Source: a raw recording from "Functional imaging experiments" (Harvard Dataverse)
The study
Two-photon imaging of one mushroom body output neuron type (MBON03, MBON04 or MBON22) in 27 tethered flies, single- or group-housed, each over five 5-min trials; some flies never had a second fly introduced.

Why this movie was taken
One recording of many, not chosen for its content and possibly uneventful. The adult female is head-fixed on an air-supported ball; label "iso-alone" is inferred to mean single-housed, never given a second fly. This is epoch 3 of 5, about 14 min after epoch 1 began; the file says "during", but the fly is alone. The fly's own control is epoch 1. MBON03 (MBON-beta'2mp) neurites express GCaMP6s and tdTomato. Single plane, three panels of one field: top, green GCaMP6s (calcium); middle, GCaMP6s dF/F, black (0 or less) to pale yellow (1.5 or more), F0 each pixel's 20th percentile, dim pixels damped; bottom, magenta tdTomato, calcium-insensitive. 300 frames, 1.00 s apart, each a mean of 8 raw frames; 0.311 µm/pixel; orientation unknown. No timed stimulus; walking not shown. Aligned on tdTomato, smoothed; exposed edges filled by reflection. Focal drift, deformation and bleaching are uncorrected, so changes shared with tdTomato may not be calcium. The authors excluded the first minute (possible laser-onset effect).

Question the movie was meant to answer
Does GCaMP6s signal in MBON03 neurites change over five minutes in a fly alone, where and when, and is any change independent of tdTomato?

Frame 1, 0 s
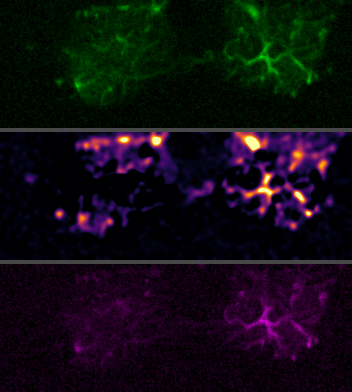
MBON-β'2mp (MBON03) is a glutamatergic mushroom body output neuron. In other work, its dendrites pool cholinergic Kenyon cell input in the β'2 compartment, where PAM dopamine neurons adjust those synapses, and its output helps set the valence of behaviour. Two arbors are in the plane. Each hemisphere has one such cell, which arborizes in the opposite β'2mp and is not among the few MBON types with bilateral dendrites [PMC4273437], so these are most likely two sister neurons; the fine neurite between them may be one of their midline-crossing processes. One arbor has thick branches radiating from a junction, while the other is mostly a diffuse mesh of thin neurites, as if the plane cuts the two at different levels. With no fly introduced and no timed stimulus, the recording probes ongoing activity.

At the start, calcium appears above the later F0 in part of the field: the thick branches, a few swellings and patches at the field's edge reach high dF/F, while the middle of the diffuse arbor sits near or below baseline. The edge patches have little matching tdTomato, so GCaMP6s there is not simply tracking the amount of neurite in plane. The thick branches are strong in tdTomato too, so a focus or bleaching contribution is possible. One frame cannot separate a calcium elevation from a laser-onset effect; whether the signal falls while tdTomato holds will be the test.

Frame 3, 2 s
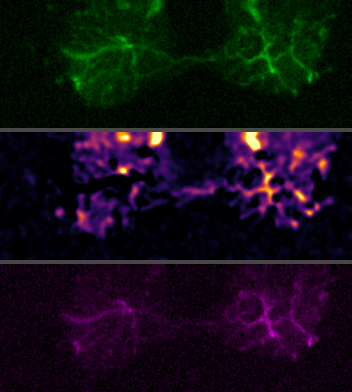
The imaging plane now crosses a different depth of MBON03, so this is not evidence of a calcium event. Little changes in the first second. By 2 s the formerly diffuse arbor shows a thick, curved primary branch with side branches, and the other arbor's junction gains a longer descending limb. Both appear in tdTomato as well as GCaMP6s, too abruptly for neurite growth. Proboscis, gut or leg muscle movement could shift the brain this way, but a focus adjustment at the start of the scan would look the same; this fly's two earlier epochs show no such opening steps.

The new thick branch stays near or below zero dF/F, so its F0 is already high: it is probably in plane for much of the recording. The dark middle of that arbor in the first frame was therefore probably the branch missing from the plane, not low calcium. The neurite between the arbors now looks more continuous, strengthening the case for a connecting process. The patches at the field's edge remain bright with little tdTomato, but lie where reflected fill could intrude.

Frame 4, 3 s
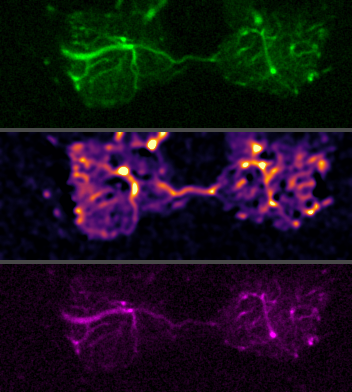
MBON03 is sampled at yet another level rather than switching to a new activity state, whether the brain moved or the focus did. Within one second the arbor with the branching junction loses much of that junction and shows one long curved branch ending in a bright spot, while the opposite arbor's thick branch sharpens. tdTomato shows the same rearrangement, and neurites cannot rebuild that fast.

The thick branch's dF/F rises from at or below zero to mostly positive, but GCaMP6s and tdTomato both roughly double there, so better focus accounts for nearly all of the gain. The neurite between the arbors is now continuous with the thick branch's junction, which supports a connecting, probably midline-crossing, process. Its GCaMP6s rises strongly, yet its tdTomato rises by at least as large a factor, so the bright dF/F along it is mainly the process coming into plane, with no separate calcium rise to be seen.

The patches near the field's edge now resolve partly into processes, so they are probably real neurites, still with little tdTomato.

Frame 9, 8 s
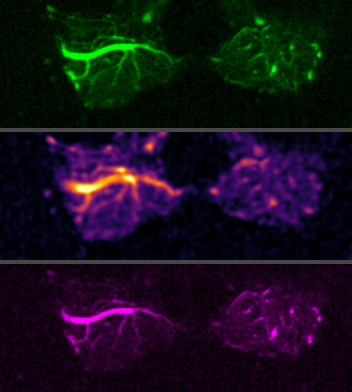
MBON03 stays near one depth for about four seconds with little calcium change, then is sampled abruptly at another level. From 3 to 7 s its branching pattern holds. In the arbor with the thick branch, that branch peaks in dF/F around 4 s and returns to about zero, while both meshes stay well above F0. The branch's GCaMP6s and tdTomato fall by the same amount, nearly 40%, so it is slipping out of focus rather than losing calcium. The mesh around it dims by only about a tenth, again in both labels.

By 8 s the thick branch and its side branches brighten more than twofold in both labels, the connecting neurite loses its middle, and the opposite arbor's long branch gives way to short segments and bright spots. Such remodelling in one second is too fast for neurite growth, and because the branch's tdTomato gains at least as much as its GCaMP6s, its near-maximal dF/F is no calcium burst. The mesh around the branch hardly changes across the step, and the opposite mesh dims in both labels.

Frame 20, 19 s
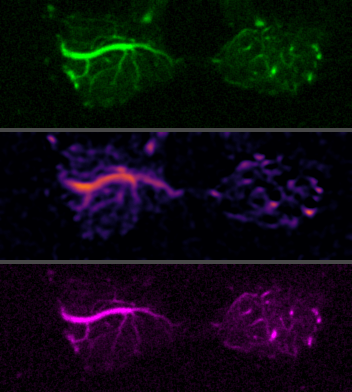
MBON03 now gives its first reasonable sign of calcium change, because the neurites hold nearly the same layout while GCaMP6s moves without a matching change in tdTomato. Both arbors and the stubs of the connecting neurite dim together from 8 to 12 s, brighten again by 14–15 s, and fall to their lowest by 19 s. The fine mesh drops most clearly toward baseline, whereas tdTomato in the thick branch and opposite swellings stays similar.

Such a shared rise and fall over seconds would fit fluctuating Kenyon cell drive reaching both sister neurons, or some coupling between them, but neither is shown. The opposite arbor's mesh changes texture slightly at 14 s, so a small depth shift may contribute to the rebound; the later decline is cleaner. A laser-onset effect could add to the overall fall.

The thick branch's remaining high dF/F is probably part focus and part calcium: it is better in plane than during its F0 frames, but its GCaMP6s exceeds F0 by more than its tdTomato does.

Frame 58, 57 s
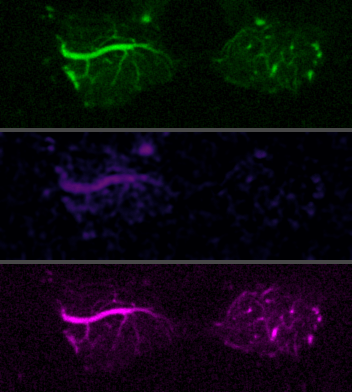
MBON03's calcium probably falls in both arbors over this interval, in waves rather than steadily. GCaMP6s keeps sinking past 19 s to a low near 23 s, recovers to a broad high around 25–37 s, drops by 44–46 s, rebounds at 50–51 s and is near its lowest now. The fine mesh sinks toward baseline and the opposite arbor's swellings lose nearly all their dF/F, although their tdTomato stays strong. The thick branch also drops by roughly half from its high while its tdTomato holds, so its earlier high dF/F was partly calcium, not only better focus.

The highs are less secure: at 25 s the thick branch loses signal in both labels as the connecting neurite becomes clearer, a depth shift, and a smaller shift near 48 s precedes the 51 s rebound. The net fall from 38 to 57 s is cleaner because the layout nearly matches.

Waning Kenyon cell drive common to both arbors could explain this, but its source is not shown. Rebounds argue against bleaching alone; a laser-onset effect remains possible within this first minute.

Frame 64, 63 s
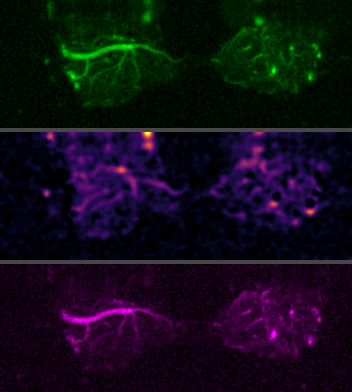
MBON03 is resampled at a different depth, and calcium probably begins to rise in both arbors as this happens. From 57 to 60 s the thick branch's dF/F fades and the picture shifts gradually. By 61 s the branch is dimmer by about a third in tdTomato as well, while fine branches, the connecting neurite's stubs and new segments in the opposite arbor come into view in both labels. The opposite arbor's swellings gain dF/F on one side and fall to zero on the other, the mark of structures that have moved, not of local calcium hot spots.

The plane swings most of the way back at 62 s and settles by 63 s. The opposite mesh brightens first, by 60–61 s, and stays raised; the mesh around the thick branch follows at 62–63 s, gaining about a fifth in GCaMP6s with only a slight tdTomato gain. This could be renewed Kenyon cell input to both neurons, but so close to a depth shift, residual settling remains possible. The very high patches at the field's edge lie where reflected fill may intrude, so they are weak evidence.

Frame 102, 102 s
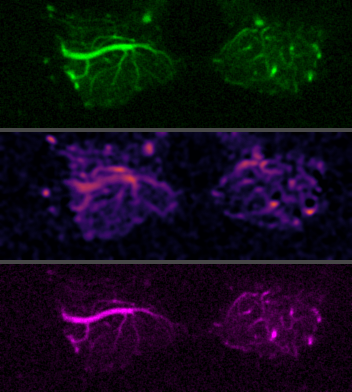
MBON03 probably goes through repeated rises and falls in calcium shared by both arbors, now beyond the first minute, so laser onset is a less likely explanation. From 63 to 69 s the thick branch's dF/F jumps from near zero, but a curved terminal branch also comes into view while the connecting neurite recedes, so a depth change contributes.

Until 96 s the main branches keep nearly the same layout. GCaMP6s stays high from 67 to 77 s, is low at 83–84 s, highest at 88 s and low again at 96 s. The fine mesh of both arbors follows these swings, with the opposite mesh near baseline at both lows, while tdTomato in the main branches stays about steady. Bleaching cannot produce the rebounds. Common Kenyon cell drive or a brain-wide state change could, but neither is shown.

At 97–98 s the plane shifts briefly: the thick branch dims in both labels and the process toward the midline appears. By 100–102 s the usual layout is nearly back and both meshes stand above their 96 s low, so part of the recovery is probably calcium. Paired high and zero dF/F at the opposite swellings still marks displacement there, so the mesh is better evidence.

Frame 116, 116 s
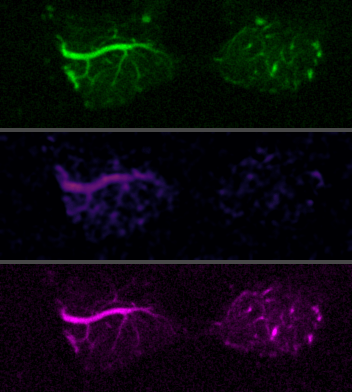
MBON03 probably holds the elevated calcium it had regained by 102 s for several more seconds, then loses much of it in both arbors. The thick branch reaches its highest dF/F around 107–109 s and the meshes stay raised, which makes the recovery noted at 102 s more credible. From 111 s both meshes fade together. By 116 s the opposite one is close to baseline, and the thick branch has fallen by about half while its tdTomato, like that of the opposite swellings, stays strong.

The fall takes about 7 s, probably longer than GCaMP6s decay alone would need after an abrupt stop, so activity may be winding down gradually. Waning common input remains a guess.

A small depth shift accompanies the fall: the curved terminal branch and a thin neurite beside the thick branch fade as a short side branch appears, in tdTomato too. Their losses are therefore not good calcium evidence; the shared decline in the meshes is stronger, though defocus may add to it.

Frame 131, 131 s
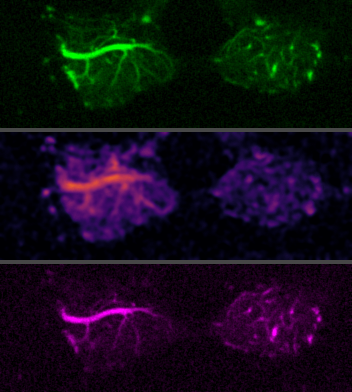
MBON03 probably shows its clearest calcium rise so far: both arbors bottom out at 119 s and recover in two surges, with a partial setback between them. By 121 s the mesh around the thick branch fills with dF/F, while that branch gains mainly at one end; most of its length follows by 123 s. Fine dendrites could lead because they receive the input and have little volume to fill, but at 121–122 s tdTomato gains in the mesh and dims slightly in the branch, so a focus change exaggerates the lag.

The mesh drop at 126 s is less secure, since side branches change with a small depth shift. From 129 to 131 s GCaMP6s climbs again. Compared with 116 s, the main layout is nearly the same and tdTomato is only 5–8% stronger, whereas GCaMP6s in the mesh around the branch is about 40% stronger, so better focus explains little of the net gain. The opposite mesh rises less. Renewed common Kenyon cell drive, unequal between sides, would fit but is a guess.

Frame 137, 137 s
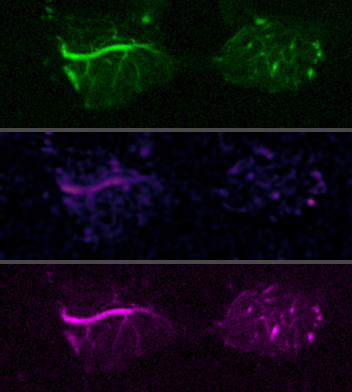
MBON03 probably loses most of its calcium rise in both arbors, and this is the movie's cleanest fall so far. The mesh around the thick branch fades from 131 s and is nearly at baseline by 136 s, the opposite mesh also sinks to patchy, near-zero dF/F, and the decline then levels off. The layout holds, and tdTomato falls by only 1–3% in the meshes and 8% in the thick branch, while GCaMP6s falls by about 28% and 17% in the two meshes and 25% in the branch, so defocus or bleaching is unlikely to explain it. The curved terminal branch is telling: its GCaMP6s nearly disappears while its tdTomato remains, unlike at 116 s, when both faded.

The thick branch falls more slowly and keeps about half its dF/F. Its larger volume may clear calcium more slowly, or part of its dF/F may be a focus offset. Uneven dF/F at 132 s along that branch and at the opposite swellings is probably brief displacement. Fading Kenyon cell drive, with GCaMP6s decay smoothing its end, would fit but is not shown.

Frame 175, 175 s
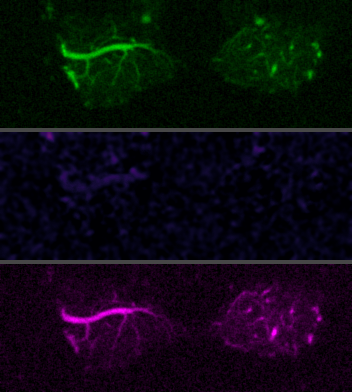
MBON03 probably lets its calcium run down to the lowest level so far, rises for about ten seconds, then sinks again, with both arbors sharing each phase. From 137 to 150 s the meshes and the thick branch fall to about zero dF/F while layout and tdTomato hold nearly steady. Because the thick branch loses its remaining dF/F without moving, that remainder at 137 s was probably mostly calcium rather than a focus offset. Zero here means near F0, not silence.

Both meshes begin to fill at 154–155 s. At 156 s the connecting neurite's stubs sharpen, so the plane shifts as the rise is under way. The rise nevertheless peaks at 157–159 s, with GCaMP6s up by nearly 80% in the mesh around the thick branch and about 45% in the opposite one against tdTomato gains of about a tenth, and at 159–160 s the earlier layout is back while the dF/F is still high. That makes a real calcium rise likely. It halves by 162 s, fades by 168 s and is nearly gone now. A burst of shared Kenyon cell drive could explain this, but that is a guess; bleaching may deepen the lows but not produce the rise.

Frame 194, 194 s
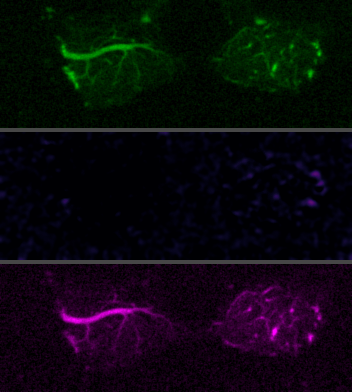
MBON03 probably stays in its low-calcium state, interrupted by one brief, modest rise shared by both arbors. After sinking to about F0 or below at 178 s, the neurites are displaced at 179–180 s: the process toward the midline extends and the edge patches are stretched into the fill zone. By 181 s the usual layout is back, yet the mesh and thick branch are filled with dF/F, and the opposite mesh rises less. GCaMP6s is up by about 60% and a third in the two meshes while tdTomato is within about 5% of its 178 s level, so refocusing is an unlikely cause. Most of the gain is gone by 185 s. That is brief enough to suggest a short burst of input followed by GCaMP6s decay, rather than the longer swings seen earlier. A bout of behaviour could underlie both the movement and the rise, but that is a guess.

From 188 s the thick-branched arbor settles at or below F0, and stays there now. Its tdTomato in the thick branch holds much better than its GCaMP6s, so bleaching or defocus alone is a poor explanation, though either may deepen the low. The opposite arbor's swellings keep small positive patches, but its fine neurites are slightly crisper in tdTomato, so focus or displacement could account for that asymmetry.

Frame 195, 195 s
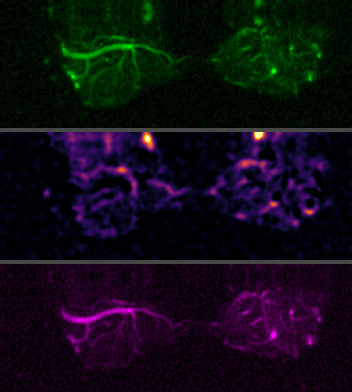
MBON03 is most likely caught in an abrupt brain movement and the start of a calcium rise at the same time. Within one second a fine branch appears alongside the thick branch, its side branches are rearranged, and the process toward the midline extends into the gap. tdTomato shows the same changes, too fast for growth, so dF/F along these newly visible branches is mainly anatomy entering the plane. The faint, nearly continuous link between the arbors again favours a connecting neurite.

The meshes tell a different story. GCaMP6s gains nearly half in the mesh below the thick branch without any tdTomato gain, and close to 40% in the opposite mesh against less than 10% in tdTomato, so movement alone is a poor explanation there. The thick branch stays near zero dF/F, but its tdTomato has dimmed by about a tenth, which hides any rise. The opposite swellings show paired gains and losses, as displacement would produce. Whether the mesh signal persists once the layout settles will be the test. The intense edge patches are stretched in the reflected-fill zone, so they say nothing reliable about calcium.

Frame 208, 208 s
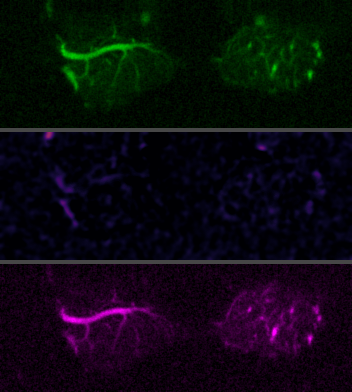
MBON03 most likely completes a brief calcium rise shared by both arbors, then returns to its low state. By 197 s the plane is back near its usual level, yet dF/F fills both meshes, the thick branch and its side branches. GCaMP6s in both meshes is still about half above its level before the movement, so the rise seen there at 195 s was calcium and not only displacement. The opposite mesh rises about as much as the other, unlike the weaker responses seen there earlier.

The signal eases by 199 s, is patchy at 201 s and is near F0 in both meshes by 206 s, while tdTomato in the main branches and swellings holds, so neither bleaching nor defocus easily explains the fall. The thick branch again fades a little later than the mesh. A short burst of shared Kenyon cell drive followed by GCaMP6s decay would fit. Because the rise appears in the same second as a brain movement, one bout of behaviour or arousal might underlie both, but that is a guess.

The faint dF/F left at the thick branch's lateral end and the short process beside it may reflect slight displacement.

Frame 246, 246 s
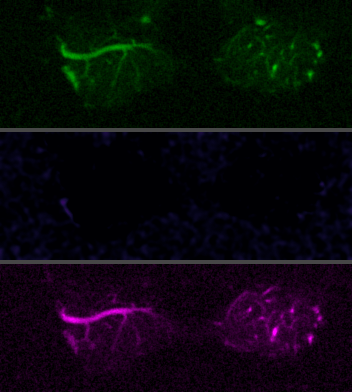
MBON03 probably settles into its longest low-calcium state so far, in both arbors at once. The thick branch's last traces of dF/F fade after 214 s, and by 221 s both meshes are at or below F0, where they largely remain through 246 s. Over the interval GCaMP6s in the thick branch dims by nearly a third, whereas tdTomato there loses only about 5% and the opposite arbor's fine neurites look slightly crisper. Defocus is therefore a poor explanation, but GCaMP6s bleaching faster than tdTomato could contribute to so sustained a low.

The two sides part briefly near 231 s. The opposite mesh and swellings gain about a quarter in GCaMP6s over three seconds with little tdTomato change, while the arbor with the thick branch stays below F0; the opposite side has sunk again by 240 s. This could be a small rise in one neuron only, but the layout shifts slightly at the same moment, so it is weak evidence. The short process beside the thick branch keeps changing spots of dF/F, probably from displacement.

Sustained weak Kenyon cell drive would fit, as would inhibition from GABAergic MBON11, which contacts MBON03's dendrite in the connectome [PMC7909955], but neither is shown. The neurons are not necessarily silent, because F0 is only a relative floor.

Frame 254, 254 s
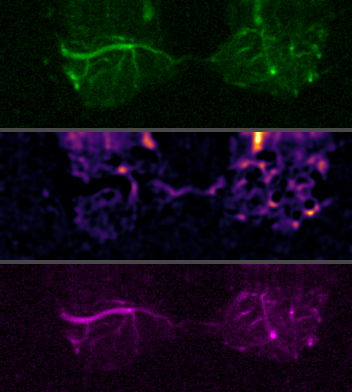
MBON03 stays in its low state until about 251 s, then is sampled at a new depth as the brain moves, probably with a calcium rise starting on top. By 253 s the opposite arbor shows a long branch ending in a bright spot and the curved terminal branch reaches toward the midline, in tdTomato as well, yet most dF/F is still near zero.

By 254 s dF/F spreads through the opposite mesh, less strongly through the mesh below the thick branch, and along the connecting neurite, now nearly continuous between the arbors. The layout still changes somewhat in that second, but tdTomato shows no comparable gain in the meshes, so movement alone may not explain the spread. The holes at displaced swellings and the low dF/F of the thick branch, which is dimmer in tdTomato, fit the depth change.

This resembles 195 s, when movement preceded a shared rise; arousal or a bout of behaviour could drive both, but that remains a guess. Persistence at a settled depth would strengthen the calcium reading.

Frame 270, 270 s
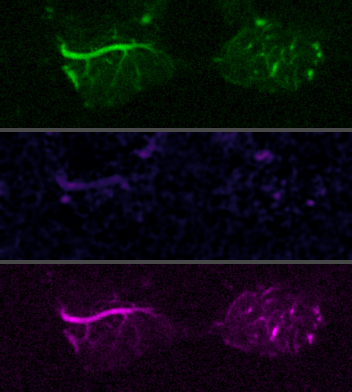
MBON03 probably keeps a modest calcium rise in both arbors through repeated depth shifts, and loses most of it by 270 s. By 255–257 s the usual plane is back. The thick-branched arbor's mesh looks close to F0 at 257 s and the opposite mesh a little higher, but both had been below F0 before the movement: their GCaMP6s is still about 40–50% above its 252 s level, with tdTomato unchanged. The spread of dF/F at 254 s was therefore calcium as well as displaced anatomy.

At 258–259 s the opposite arbor's long branch and the connecting neurite return, with dF/F tracing them much as at 254 s, so those outlines are mainly the plane moving. At 260–262 s the layout settles again and dF/F fills both meshes and the thick branch. A smaller shift at 263 s interrupts, and the signal persists at 265 s. From 267 to 270 s both meshes drop to just above F0 while tdTomato holds, fast enough to fit GCaMP6s decay after input stops. The thick branch peaks and fades later than the meshes, but its strong tdTomato allows some focus offset.

As at 195 s, the rise comes with movement; shared arousal remains a guess.

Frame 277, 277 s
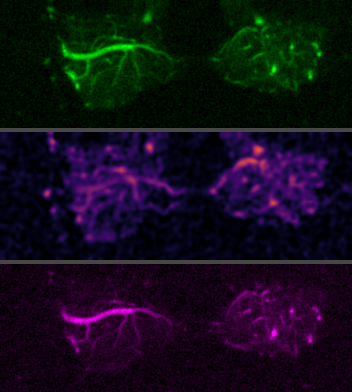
MBON03 probably starts a new calcium rise in both arbors, in step with small brain movements. Through 274 s both meshes stay near F0, with only thin outlines of neurites, including the process toward the midline, gaining dF/F as small displacements come and go. The meshes brighten slightly at 275 s, partly in tdTomato too. At 276 s dF/F fills the opposite mesh diffusely and, more weakly, the other mesh and the thick branch, while the layout is close to that at 270 s and tdTomato is at most slightly stronger. The opposite arbor leads or responds more strongly here, unlike in most earlier rises.

By 277 s the signal is stronger on both sides, but the curved terminal branch and the opposite arbor's arched branch also sharpen in tdTomato, so their high dF/F is partly anatomy. The diffuse opposite mesh gains no tdTomato, which favours calcium there.

The rise is under way before the larger displacement at 277 s, but smaller ones at 273–275 s precede it, so the order of movement and calcium cannot be settled. Shared Kenyon cell drive or arousal could produce both, but neither is shown.

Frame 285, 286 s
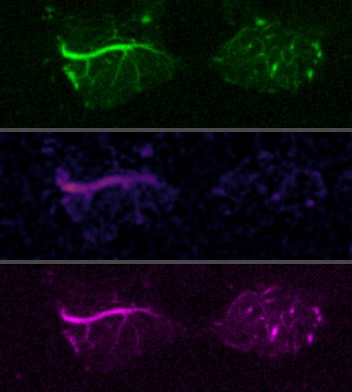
MBON03 most likely completes a genuine calcium rise shared by both arbors, one of the clearest since the long low. The mesh around the thick branch fills with dF/F by 278 s and stays raised to 283 s, while the thick branch peaks around 280–283 s. This persistence supports the calcium reading at 277 s, although the arched branch and connecting neurite recede by 281 s with a small depth shift.

The opposite mesh leads and also fades first. Its drop by 281 s is partly confounded by that shift, but it weakens further by 283 s in a similar layout while the other arbor stays high. The two sides may therefore receive unequal input.

Both meshes fall steeply by 285 s and approach F0 now, while tdTomato holds and the opposite swellings look slightly brighter in it. Defocus or bleaching is therefore unlikely; input ending, followed by GCaMP6s decay, would fit but is a guess. The thick branch again lags, probably from slower calcium clearance, though a focus offset may contribute.

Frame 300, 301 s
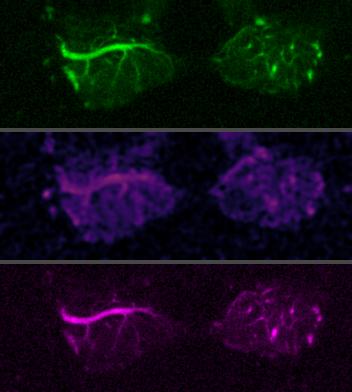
MBON03 most likely ends the recording with a new calcium rise shared by both arbors, after returning to its low state. The thick branch's lingering dF/F is gone along most of its length by about 291 s. GCaMP6s falls faster than tdTomato there, so the lag at 286 s was at least partly calcium, but tdTomato also dims by more than a tenth as the branch slips out of focus near 291–292 s. The meshes then lie near F0.

At 298 s the brain shifts in depth: the connecting neurite is traced in dF/F, while the meshes remain low. Both meshes climb over the next three seconds as the plane returns. By 301 s the layout is close to that at 286 s and tdTomato is only slightly stronger, yet dF/F fills both meshes and the thick branch about equally. The opposite arbor's arched edge and the small hole near its midline tip may reflect slight displacement, but the diffuse gain is hard to explain that way. Bleaching cannot produce it either.

As at 195 s, the rise comes on the heels of a movement. Shared arousal or Kenyon cell drive could link the two, but that is a guess.

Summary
MBON03 dendrites, in other work, pool Kenyon cell input in the β'2 compartment, and dopamine adjusts those synapses. Here two arbors, probably sister neurons of the two hemispheres, appear joined by a fine, probably midline-crossing neurite. In the first 8 s the sampled depth stepped several times, by brain movement or refocusing, so early changes in branching are anatomy entering the plane. Once the layout settled, both arbors rose and fell in calcium together over seconds to tens of seconds. GCaMP6s had fallen in both by 57 s, then swung repeatedly, with highs near 67–77, 88, 107–109 and 131 s and a clean fall by 136–137 s. From about 150 s MBON03 was mostly low, broken by rises peaking near 158, 181 and 196 s, and reached its longest low at 221–252 s. Rises returned at 254–268 and 276–283 s, and another was under way at 301 s. Shared Kenyon cell drive or arousal could produce these swings, but neither was shown.

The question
Yes for change, with limits. GCaMP6s changes in a fly alone, in the fine meshes, thick branch and side branches of both arbors. The best evidence independent of tdTomato is the fall from 131 to 137 s, the rises peaking at 158, 181 and 196 s, the contrast between 252 and 257 s, the 283–286 s fall, and the contrast between 246 s and 301 s, all at closely similar layouts. New branches and outlines at 0–8, 61, 98, 156, 180, 195, 253–254, 258–259 and 298 s are depth shifts, though mesh calcium often rose around them. GCaMP6s relative to tdTomato fell by about a quarter from 60–90 s to 211–240 s; tdTomato in the thick branch also declined by about a quarter across the recording, so slow drift or bleaching exaggerates the raw decline, while the later rises show that bleaching is not the main cause. Similar swings occur in the same fly's first two epochs, so nothing here is special to this epoch; whether being alone matters needs flies with company.

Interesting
First, both arbors rise and fall together: tdTomato-normalised mesh signals correlate at about 0.9 after the first minute, also among frames at the same depth, and at 0.94 and 0.86 in epochs 1 and 2. MBON03 lacks bilateral dendrites [PMC4273437], so this is probably synchrony between two cells, suggesting common input or coupling between them. I am confident of the synchrony, not its cause; shared motion may add a little, and near 231 s one side brightened alone. Silencing Kenyon cells on one side, or cutting the crossing neurite, would test it.

Second, the thick branch trails the mesh around it by about 1 s on average, as at 206, 270 and 286 s. Slower calcium clearance in a larger volume could explain this. I am moderately confident, since its lingering signal fell with steady tdTomato by 150 s, but defocus can mimic a lag and contributed near 291 s. Fast volumetric imaging, with a voltage indicator for comparison, would test it.

Third, several rises come with brain movements, as at 61, 180, 195, 254, 275 and 298 s, more often than time-shifted comparison predicts in this epoch; the link was weak in epochs 1 and 2. Activating glutamatergic MBONs of this group promotes wakefulness [PMC4273436], so arousal might drive both. I have low confidence, because movement also creates false dF/F and neither reliably comes first. Synchronised ball and proboscis tracking, aligned to ratio-corrected calcium from volumes, would test it.

